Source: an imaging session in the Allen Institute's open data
# A lone patch and a patch against the flow drive different cells in mouse visual cortex

One excitatory cell in this mouse's primary visual cortex tripled its fluorescence when a small patch of dots moved on a black screen. When dots filled the rest of the screen as well, it lost 99% of its activity, even if the patch moved straight against them. Another cell in the same plane ignored the lone patch and fired hardest when the patch moved up through a field moving down.

A simple account of how moving objects stand out gives both jobs to one cell: a matching background suppresses it, and a conflicting background releases it. In this session the jobs were largely divided. About a tenth of the cells in three visual areas reported a patch with nothing around it. A smaller set preferred conflict between patch and background, and as many again preferred agreement. The mouse's state rescaled these signals but mostly preserved them. A site in a fourth area barely responded to the screen and produced bursts of its own.

## The circuit and the experiment

Excitatory cells in layer 2/3 of primary visual cortex (V1) each respond to a small part of the scene, their receptive field. Horizontal connections, inhibitory cells and feedback let the rest of the scene alter that response. V1 feeds a ring of higher areas, including the lateromedial (LM), posteromedial (PM) and rostrolateral (RL) areas. Coherent dot motion is known to drive cells across V1 and several higher areas, rather than in one specialised region (Sit and Goard, 2020).

A four-month-old female mouse, head-fixed on a running disc, watched a screen for 69 minutes with no task. Her excitatory cells carried the calcium indicator GCaMP6f. All four areas were imaged together about 11 times a second, each at two depths between 127 and 243 µm. The sample holds 635 cells: 203 in V1, 119 in LM, 123 in PM and 190 in RL. Seven cells that seemed to appear at both depths are counted once. "Activity" below means calcium events inferred from fluorescence, an indirect measure of spiking.

After receptive-field mapping and a short set of gratings came 2,024 one-second displays of dots on black, half a second apart. Each showed a central patch alone, a uniform full field, or the patch inside a surround moving another way. The patch was roughly 25° across, assuming the usual screen geometry. Either all the dots or 60% of them shared a direction, and a few displays had no common direction.

The dots drove 82% of cells in V1 and LM, and 59% in PM, with responses rising within about 0.1 s. The areas were not looking at the same place. In the minority of cells where they could be mapped, receptive fields lay a median 14° from the patch centre in V1, 20° in LM and 36° in PM. Unless RL is named, the results concern the 445 cells of these three areas.

## Patch cells are suppressed by every surround

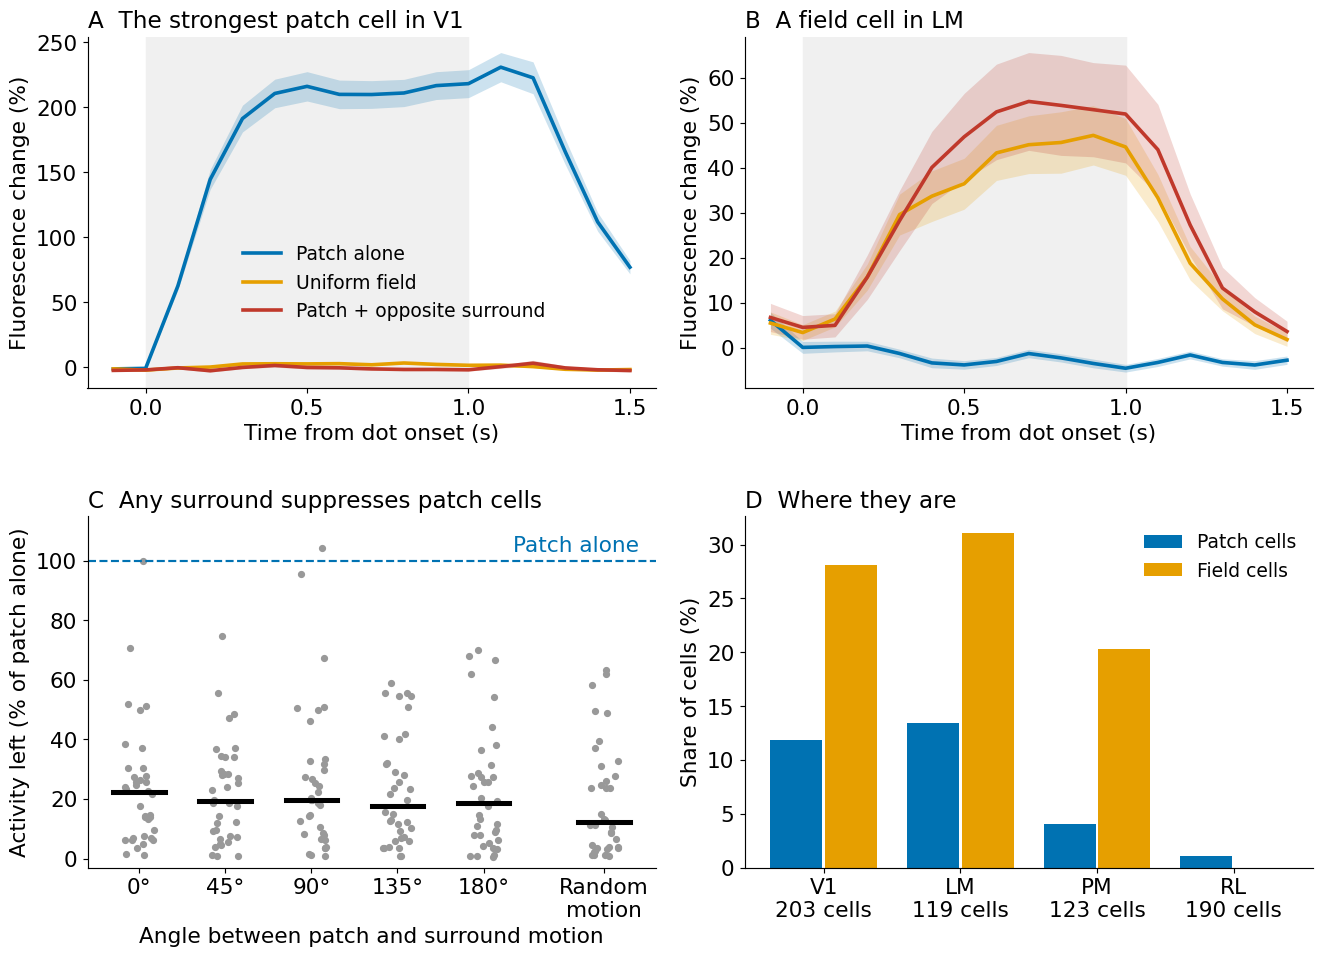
*A, B: two strong examples; grey marks the dots. C: each point is a cell, measured on trials not used to select it; bars are medians. D: share of each kind by area.*

Forty-five cells responded to the lone patch and clearly preferred it to the full field. These patch cells made up 12% of V1, 13% of LM and 4% of PM. Another 119, the field cells, had the opposite preference. The names mark the two ends of a continuum, and about 170 other driven cells had no clear preference. Many field cells probably just looked past the patch. Patch cells need another explanation, because the full field contains motion in the same place as the patch.

The direction of the surround hardly mattered to them. Among 36 patch cells identified on half the trials and measured on the rest, the median cell kept 22% of its activity in a uniform field. It kept 18–20% when the surround differed from the patch by 45°, 90°, 135° or 180°. An opposing surround gave no release (p = 0.69). A full field of incoherent motion left only 12%. For scale, activity in the blank gaps was 8%.

Suppression was complete by 0.2 s, and the cells gave no large initial burst before it took hold. Running did not lift it either. The surround left 15% of the response above baseline in the quiet mouse and 7% in the running mouse. This differs from a report that locomotion weakens surround suppression in V1 (Ayaz et al., 2013), although only 43 lone patches fell during running here.

The effect belongs to the cells and not to the neuropil, the mesh of axons and dendrites whose glow mixes with theirs. The neuropil around 39 of the 45 preferred the full field, yet 34 of the cells preferred the patch even with that glow left in.

Inhibition pooled over a wide region and over all directions would produce this behaviour. Somatostatin interneurons are known to supply surround suppression in upper V1 (Adesnik et al., 2012), so they are a plausible source, but none were recorded. The full field was also much brighter than the lone patch. The pupil narrowed by 9% after one and widened by 25% after the other. That change comes too late to start the suppression, but a response to total light, perhaps beginning in the retina, could contribute.

## Other cells depend on the angle between the two motions

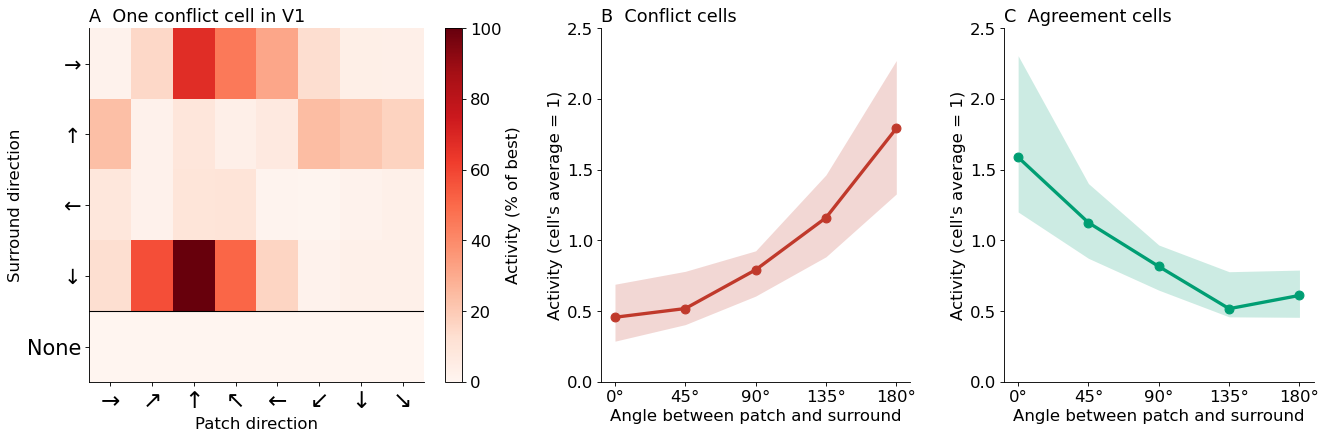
*A: the strongest conflict cell, for every pairing of directions. B, C: median and middle half of the cells, on trials not used to select them. All motion is fully coherent.*

Twenty-six cells (6%) grew more active as the angle between patch and surround widened, and 30 (7%) grew less active. Chance would give about two of each. The conflict cells were about four times as active for opposite motion as for uniform motion. The agreement cells were about 2.6 times as active for uniform motion as for opposite motion. Most showed their preference clearly for only one or two of the four surround directions.

Only one conflict cell was also a patch cell, though groups this small would share just two or three by chance. The better evidence for a division is that the typical conflict cell gave only a fifth of its best response when the patch appeared alone. The strongest preferred an upward patch in a downward surround. It gave less than 1% of that response to the upward patch alone, 3% to a uniform downward field and 9% to a uniform upward field. In 22 of the 26, the best pairing evoked more than the lone patch and the matching uniform field added together, by a median factor of 2.9 across the group. These responses are therefore more than a patch response released from suppression. The surround must add drive or remove some standing inhibition.

About nine in ten conflict or agreement cells identified in one behavioural state, quiet or aroused, kept the same preference in the other. Among displays that all contained a patch boundary, 20 cells still grew more active with the angle and 13 less active, so the mere presence of an edge does not explain the effect. It did depend on clean motion: at 60% coherence the conflict cells' preference was much flatter.

The two groups roughly cancelled, and the typical responsive cell had no preference for conflict. Summed activity in upper V1 did rise with conflict, but a few very active cells dominated that sum. V1 held 15 conflict cells and 10 agreement cells, PM held 9 and 7, and LM held 2 and 13.

Excitatory cells at the surface of the mouse superior colliculus are known to move smoothly from suppression by a matching surround to enhancement by an opposing one (Barchini et al., 2018). Such a signal could reach cortex through the thalamus. A simpler guess is that a conflict cell sums two weak inputs, from different places and tuned to different directions, and crosses threshold only when both arrive. It could instead be driven by the surround and suppressed by matching motion in the patch; the surround was never shown with an empty centre to test this. An agreement cell may be an ordinary direction-tuned cell whose receptive field spans both regions. The indicator exaggerates bursts, so the excess over the sum may be smaller in spikes.

## The background dominates the population's message

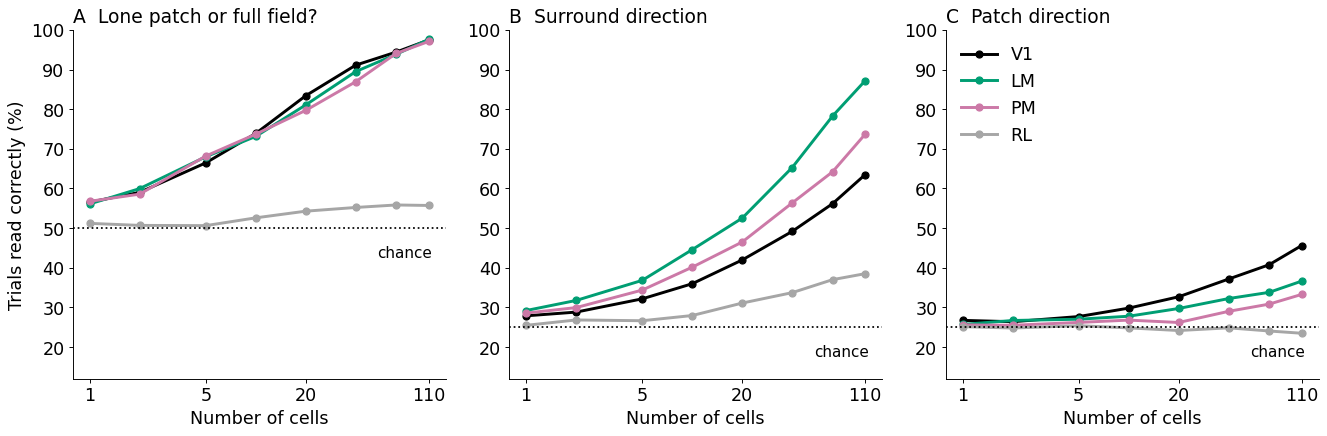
*Accuracy of a linear readout on new trials, from randomly chosen cells. B and C use the same fully coherent patch-in-surround trials, each with four possible answers.*

Forty cells from V1, LM or PM were enough to tell a lone patch from a full field on 87–91% of trials. Direction took more. With both motions on the screen, all 445 cells together gave the direction of the far larger surround on 96% of trials and the patch's on 50%, against a chance level of 25%.

The areas ranked differently on the two questions. With 110 cells each, LM gave the surround direction on 87% of trials, PM on 74% and V1 on 63%. For the patch, V1 led with 46%, against 37% in LM and 33% in PM. V1's receptive fields overlapped the patch most, which may be the whole reason for its lead. LM's advantage for the surround would fit pooling over a larger region, but it too is confounded with position.

Suppressing the patch cells did not erase the patch. With equal numbers of trials, V1 gave its direction on 49% of trials when it was alone and 40% when it was surrounded. Only a minority of patch cells were detectably tuned for direction, yet together those in V1 gave a lone patch's direction on 40–45% of trials, against about 33% for as many other V1 cells. Once the patch was surrounded, other cells carried its direction, and leaving out the patch cells barely changed the readout.

The eye also followed the background. It drifted with the surround by about 2% of a pupil diameter per display, as expected of the reflex that stabilises the retinal image. A surrounded patch had no clear pull. Eye drift does not account for the cortical signal: it gave the surround direction on only 54% of trials, and the cells still gave 91% with eye and body movement discounted.

## The V1 site favours leftward motion, and cells keep their preferences

About half the cells distinguished the four surround directions: 45% in V1, 50% in PM and 61% in LM. In V1 their preferences were very uneven: 50 of 91 tuned cells preferred leftward motion on the screen and only 6 preferred downward. The bias appeared at both depths, in the neuropil and among the most strongly tuned cells, although it weakened with arousal. LM leaned more mildly towards downward motion, which about 40% of its tuned cells preferred, and that lead nearly vanished for fully coherent dots. PM had no clear favourite.

Within a site there was no sign of a finer map. Tuning curves correlated at 0.15 for cells less than 50 µm apart, 0.13 for cells more than 200 µm apart and 0.11 between depths. Between areas the figure was −0.02. Patch and field cells were also intermingled, with a median of 37 µm from a patch cell to the nearest field cell. Shared trial-to-trial fluctuations did fall with distance, from a correlation of 0.05 between neighbours to 0.04 across a site and 0.02 between areas. A bias in the input to a whole region, sampled haphazardly by its cells, would give this pattern. With one site per area, the bias could belong to the area or to that part of the visual field.

Preferences lasted through the 51 minutes of dots. A tuned cell's preferred direction differed by a median 21° between the first and second halves, about the same as the 20° between interleaved trials. Preference for patch or field drifted a little more, correlating at 0.81 between halves against 0.93 for interleaved trials. A surround readout learned on one half scored 90% on the other.

## Fidgeting amplifies V1 almost as much as running

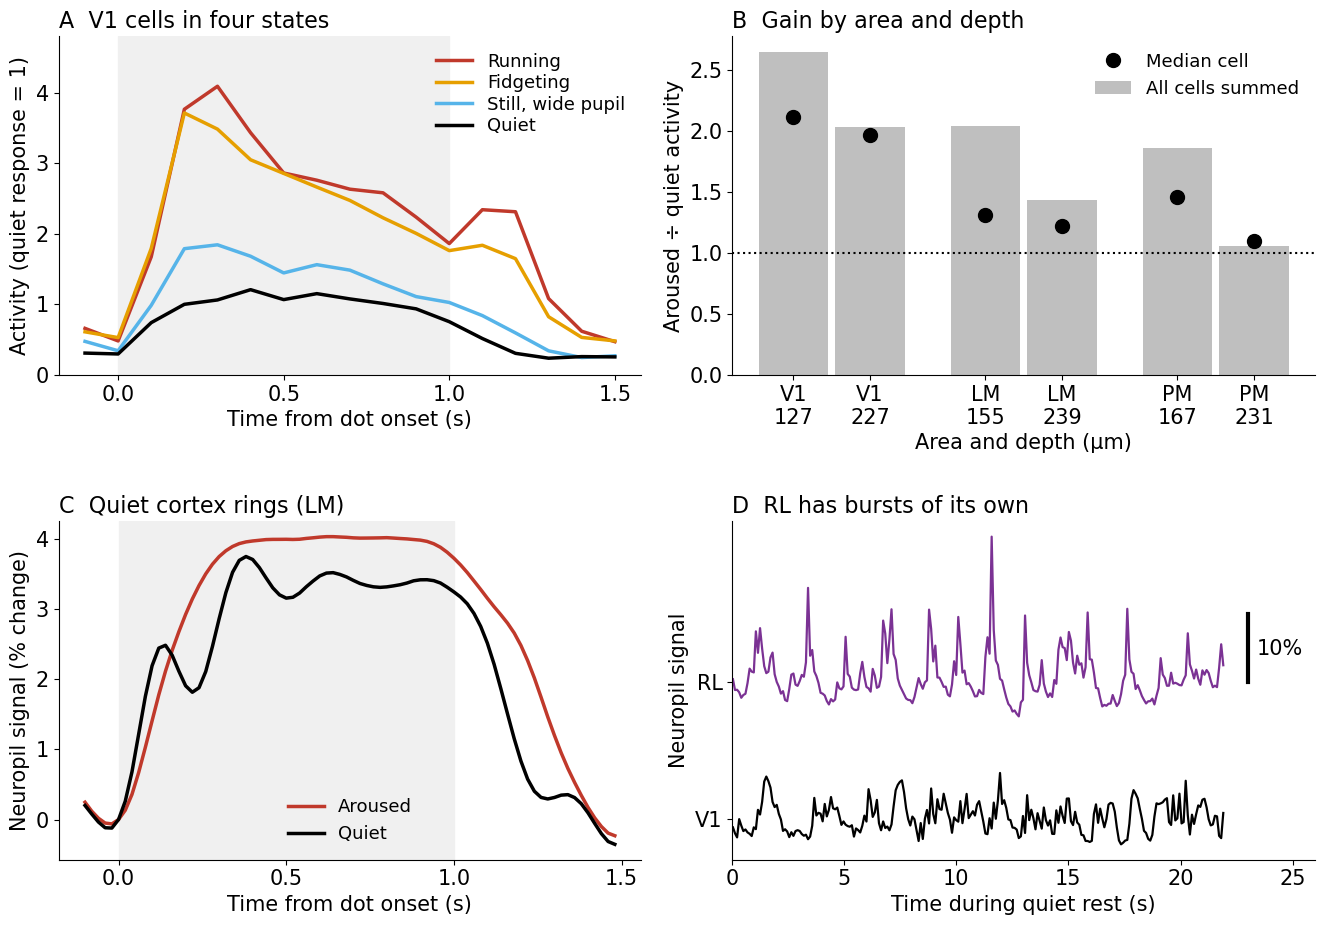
*A–C: responses to displays that filled the screen. D: simultaneous signals from upper RL and upper V1 during a stretch rich in bursts.*

The mouse was quiet, meaning still with a small pupil, on 46% of dot trials. She was aroused, with a pupil about 1.7 times as wide, on 42%. She ran on only 13%, at a slow 6 cm/s or so, and often just rocked the disc without advancing.

That fidgeting was enough. Relative to quiet, V1 activity during the dots was 1.4 times as high with a wide pupil alone, 2.6 times with fidgeting and 2.8 times with running. Extra light through the pupil is therefore unlikely to be the main cause. The increase appeared in both halves of the session and with gaze position matched. Treating every non-running trial as rest would hide much of it.

Arousal raised summed activity 2.4-fold in V1, 1.6-fold in LM and 1.3-fold in PM. In each area the upper plane gained more than the lower, and lower PM did not change. The depth difference was much smaller for the median cell, so it rests largely on a few very active cells.

More activity did not mean a better report of the background. V1 gave the surround direction on 62% of quiet trials and 63% of aroused ones, and LM on 80% and 79% (both coherences, equal trial numbers). V1's report of the patch direction did improve modestly, from 41% to 50%. One guess is that movement-linked neuromodulation lifts weak inputs over threshold, which would help a small stimulus more than one that already drives the circuit well.

## The quiet cortex rings at four cycles per second

State changed the shape of the response as well as its size. In the quiet mouse, a screenful of dots made the neuropil peak at 0.12 s, dip at about 0.24 s, and peak again near 0.38 s and 0.64 s. This damped rhythm of about 4 Hz had nearly the same timing in V1, LM and PM, and in both halves of the session. The first dip appeared on 74–78% of quiet trials and only 21–24% of aroused trials, when the average response rose smoothly. The lone patch produced no comparable dip.

Light leaking from the screen would not depend on the mouse's state in this way. Visually evoked 3–5 Hz oscillations are known from recordings inside mouse V1 cells (Einstein et al., 2017), and such rhythms have been tied to the loop between thalamus and cortex (Nestvogel and McCormick, 2022). The ringing is probably the same phenomenon, set off by a large, abrupt stimulus. Its dip coincides with the moment when the aroused cells' activity peaks, which may explain why arousal boosted V1's early response 3.2-fold and its late response only 2.1-fold. Imaging at 11 frames a second resolves the rhythm only coarsely.

## The RL site barely sees the screen and bursts on its own

RL is usually grouped with the motion-processing areas, yet the dots drove only 9 of its 190 cells. Four had a mappable receptive field, about what chance would give. The site was not wholly blind, since 110 cells gave the surround direction on 38% of trials.

Its cells were active, and its neuropil did something distinctive. The upper plane produced 511 sharp bursts, typically 11% above baseline and about 0.14 s wide. Planes in the other three areas had 26 to 95 peaks that passed the same threshold. The bursts came 12.5 times a minute in the quiet mouse and 1.9 times a minute in the aroused mouse. They were not locked to the dots and continued on a blank screen. At their peak the other areas changed by less than 1%. Together with their preference for stillness, that argues against movement of the brain.

There are two readings. The site may lie at the front edge of RL, next to touch cortex, and show that region's normal resting synchrony. Or the bursts may be abnormal. Brief epileptiform events occur in some mice carrying this indicator transgene, including one of five tested with this genotype. They are strongest in somatosensory and more frontal cortex and often absent from visual cortex (Steinmetz et al., 2017). Without an electrical recording the two cannot be separated, and this site should not be taken as typical of RL.

## What this session supports

In this one mouse, two effects of the surround were largely separate. One suppressed patch cells whatever the direction of motion. The other depended on the pairing of directions and made small groups of cells prefer conflict or agreement. A downstream circuit could use the first to detect an isolated object and the second to detect an object moving against its background. Whether the mouse does so is unknown, because she had nothing to report. The wiring proposed here is inference from other work, and each comparison between areas rests on a single site in each.

